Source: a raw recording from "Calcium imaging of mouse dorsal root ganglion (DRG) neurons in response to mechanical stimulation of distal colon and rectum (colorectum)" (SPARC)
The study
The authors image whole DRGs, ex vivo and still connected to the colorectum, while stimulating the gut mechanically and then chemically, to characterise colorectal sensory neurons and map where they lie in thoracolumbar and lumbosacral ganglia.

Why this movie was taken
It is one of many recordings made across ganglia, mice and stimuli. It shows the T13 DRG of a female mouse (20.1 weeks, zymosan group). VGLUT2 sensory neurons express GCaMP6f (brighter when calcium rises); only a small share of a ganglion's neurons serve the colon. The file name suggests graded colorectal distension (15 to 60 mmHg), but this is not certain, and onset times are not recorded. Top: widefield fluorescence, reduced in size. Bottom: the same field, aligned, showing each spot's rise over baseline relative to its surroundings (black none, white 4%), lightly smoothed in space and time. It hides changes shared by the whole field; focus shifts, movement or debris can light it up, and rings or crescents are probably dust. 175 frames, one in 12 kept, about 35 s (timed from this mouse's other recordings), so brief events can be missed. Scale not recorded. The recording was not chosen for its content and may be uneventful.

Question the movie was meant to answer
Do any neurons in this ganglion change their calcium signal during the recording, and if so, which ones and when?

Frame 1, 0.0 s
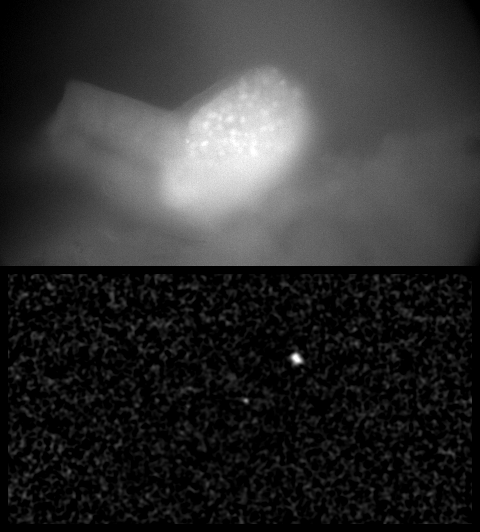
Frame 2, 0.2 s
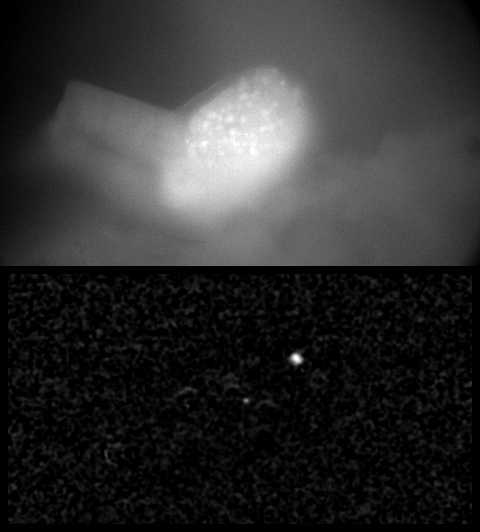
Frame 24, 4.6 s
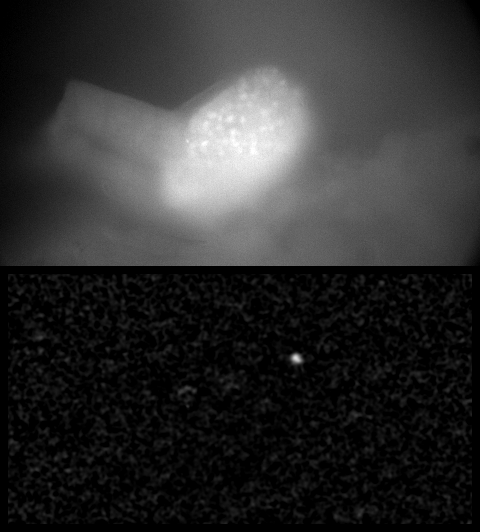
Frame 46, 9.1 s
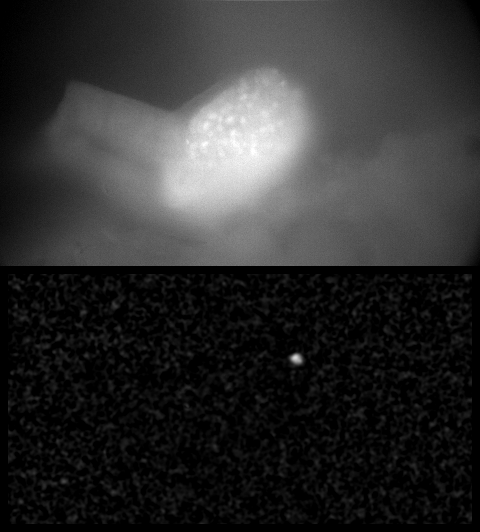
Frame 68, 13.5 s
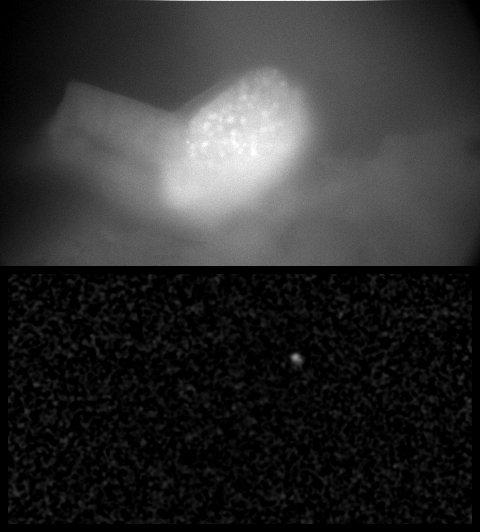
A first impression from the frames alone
One neuron holds raised calcium for many seconds, then loses it in steps with shrinking rebounds. Seen: the spot starts at the top of the map, is still strong at 9-10 s, dips at 10.9 s, recovers at 11.9 s, nearly vanishes at 14.9 s, returns at 16.7-16.9 s, is gone at 17.9-18.3 s, returns weakly at 18.9 s and is lost by 19.7 s. Its centre stays in place. Established: GCaMP6f in DRG somata usually recovers in 1-2 s, and simple clearance does not rebound. Inference: intermittent, waning firing, as in a slowly adapting or spontaneously active afferent. The later gaps between rebounds look like drop-out of whole bouts rather than a smooth fall in rate. The onset was missed, so it cannot be tied to a stimulus.

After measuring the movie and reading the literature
Already-active neuron falls silent unevenly during gut stretching
One sensory neuron had raised calcium when filming began, lost it unevenly over about 20 seconds with brief comebacks, and stayed quiet during what were probably the two strongest gut stretches, so sustained stretch is unlikely to have caused its activity.

Limits first: one soma in one recording, no spikes measured, no onset, no repeat. The cause of its activity is untested.

The bright site at the far edge of this T13 ganglion is real. It is in the deposited fluorescence as well as the map, keeps its place and width, and is absent at 16 nearby and rim control spots. Calcium falls from about 11% to baseline over about 21 s. Four of five rebounds exceed the 99th percentile for a smooth decline plus noise. Peak heights shrink; rebound sizes do not, and 'steps' is too strong. Smoothing, display scale and frame excerpting cannot have made it, though excerpting hides onset and very brief events.

Two late falls have a time constant near 0.55 s, so the indicator's own decay does not explain 20 s of elevation, and the rebounds need new calcium entry. That supports intermittent late firing (about 80%). Firing throughout is less sure (about 60%): scatter in the first 10 s is no greater than noise. That fits steady firing, but also slow clearance after an earlier burst, although a single exponential fits the troughs poorly. Loss of whole bouts is not required: smoothly falling, moderately irregular spike trains fit in 18 of 48 simulated settings.

Stimulus timing can be inferred. Lyr2_2 moves in four growing plateaus of about 5 s; the main movie follows the first and jumps within 0.42 s of the other seven edges. This fits the published 15, 30, 45 and 60 mmHg steps. The cell averages 9.0% before the first step, then 7.6, 3.4, 0.6 and 0.0%. A different site, a positive control, first rises in step 3. Sustained distension therefore very probably did not drive this cell. Whether step edges nudged it is unsettled: p=0.11 in one test and 0.017-0.18 in a stricter one, while three later edges gave nothing. Suppression by distension cannot be argued, because the decline began earlier.

The site is flat in 3 of 3 other recordings of this ganglion, only one of them from the same named layer. Each of those has a different site raised at frame 1, one strongly; 0 of 2 other ganglia showed one. Something before filming may have started such activity.

The source paper's passages treat evoked responses only. The nearest known result is PMC5898788, where 79 of 1616 DRG somata fluctuate without stimulus and bursts repeat after formalin. What remains new is one case timed against distension: an ordinary finding, and a caution that the first seconds of a recording need not be a resting baseline.

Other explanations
1. Slow clearance of a large calcium load from a burst before filming, with a few late spikes on top: about 20%. For: early scatter equals noise; slow early falls. Against: one exponential through six troughs (tau 7.9 s) misses by +1.6% at 10.7 s and predicts 15.4% at 0 s against 11.2% seen; the 4 rebounds need new entry anyway. Non-exponential clearance is not excluded.
2. Slowly adapting response to sustained distension: about 3%. Highest before step 1, zero in steps 3-4.
3. Step edges (movement, nerve tug or a dynamic response) trigger the rebounds: about 20%, overlapping with the main reading. For: 4 of 5 peaks within about 0.8 s after an edge, p 0.017-0.18. Against: nothing after 13.3 s; peak at 17.1 s precedes its edge; three later, larger edges give -0.31, -0.41, -0.34.
4. Something before filming (earlier stimulus, handling, light onset) started it: about 35%, overlapping. 3 of 3 other recordings of this ganglion have an early-raised site; start conditions unknown.
5. Drop-out of whole bouts as distinct from a smooth fall in rate: about 20%, not required. In simulation a smoothly falling rate with moderately irregular intervals is compatible in 18 of 48 settings across tau 0.4-0.8 s, 1-3% per spike, gamma shape 2-16. In an earlier run regular trains mostly gave too small and Poisson trains too large rebounds. Sufficiency only.
6. Non-spiking calcium oscillation: about 5%, untested.
7. Focus, movement, bleaching, debris: about 3%.

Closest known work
Nearest: PMC5898788 (opened), in vivo GCaMP6s in mouse DRG: 79 of 1616 somata (about 5%) fluctuate without stimulus; single or repeated bursts and intermittent firing after formalin. Same: irregular, stimulus-independent soma calcium activity. Differs: in vivo, L4, not gut, no cell followed through distension. Left as new: only this one T13 case, timed against distension steps.
PMC11017743 (opened): spontaneous soma calcium activity after CFA, proportion blocked by lidocaine on the nerve. Same kind of activity; differs in organ, indicator, preparation.
PMC6513768 (opened): same group's ex vivo colorectum with L5-S1 DRG, GCaMP6f; transients follow single spikes, return in 1-2 s, summate above 0.5 Hz. Evoked responses only in the passages read.
PMC7991386 (source, opened): same protocol, evoked only.
PMC9948025 (abstract only): spontaneous spikes in ex vivo mouse C-fibres at about 0.1 Hz, skin.

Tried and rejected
Motion, focus, bleaching and rim artefact (rejected). Dust tracking to recover movement in the main movie (failed, shifts near zero). Non-negative deconvolution into bouts (result depends on the penalty, resid sd 0.31 or 1.48; not used). Edge-locked rebounds (p=0.11; 0.017-0.18, a check: unsettled, not claimed). Single-exponential clearance (poor fit). Fast scatter as a sign of early firing (absent). Simultaneous two-layer recording (layer timing not established; not used). Light onset (not testable; no DRG match). One early map site in Lyr1_3_S, (125,204), gave 1.5% relative to its 20th percentile but only 0.14±0.09% against its late median, since it rises again; not counted. Other searches: checks.

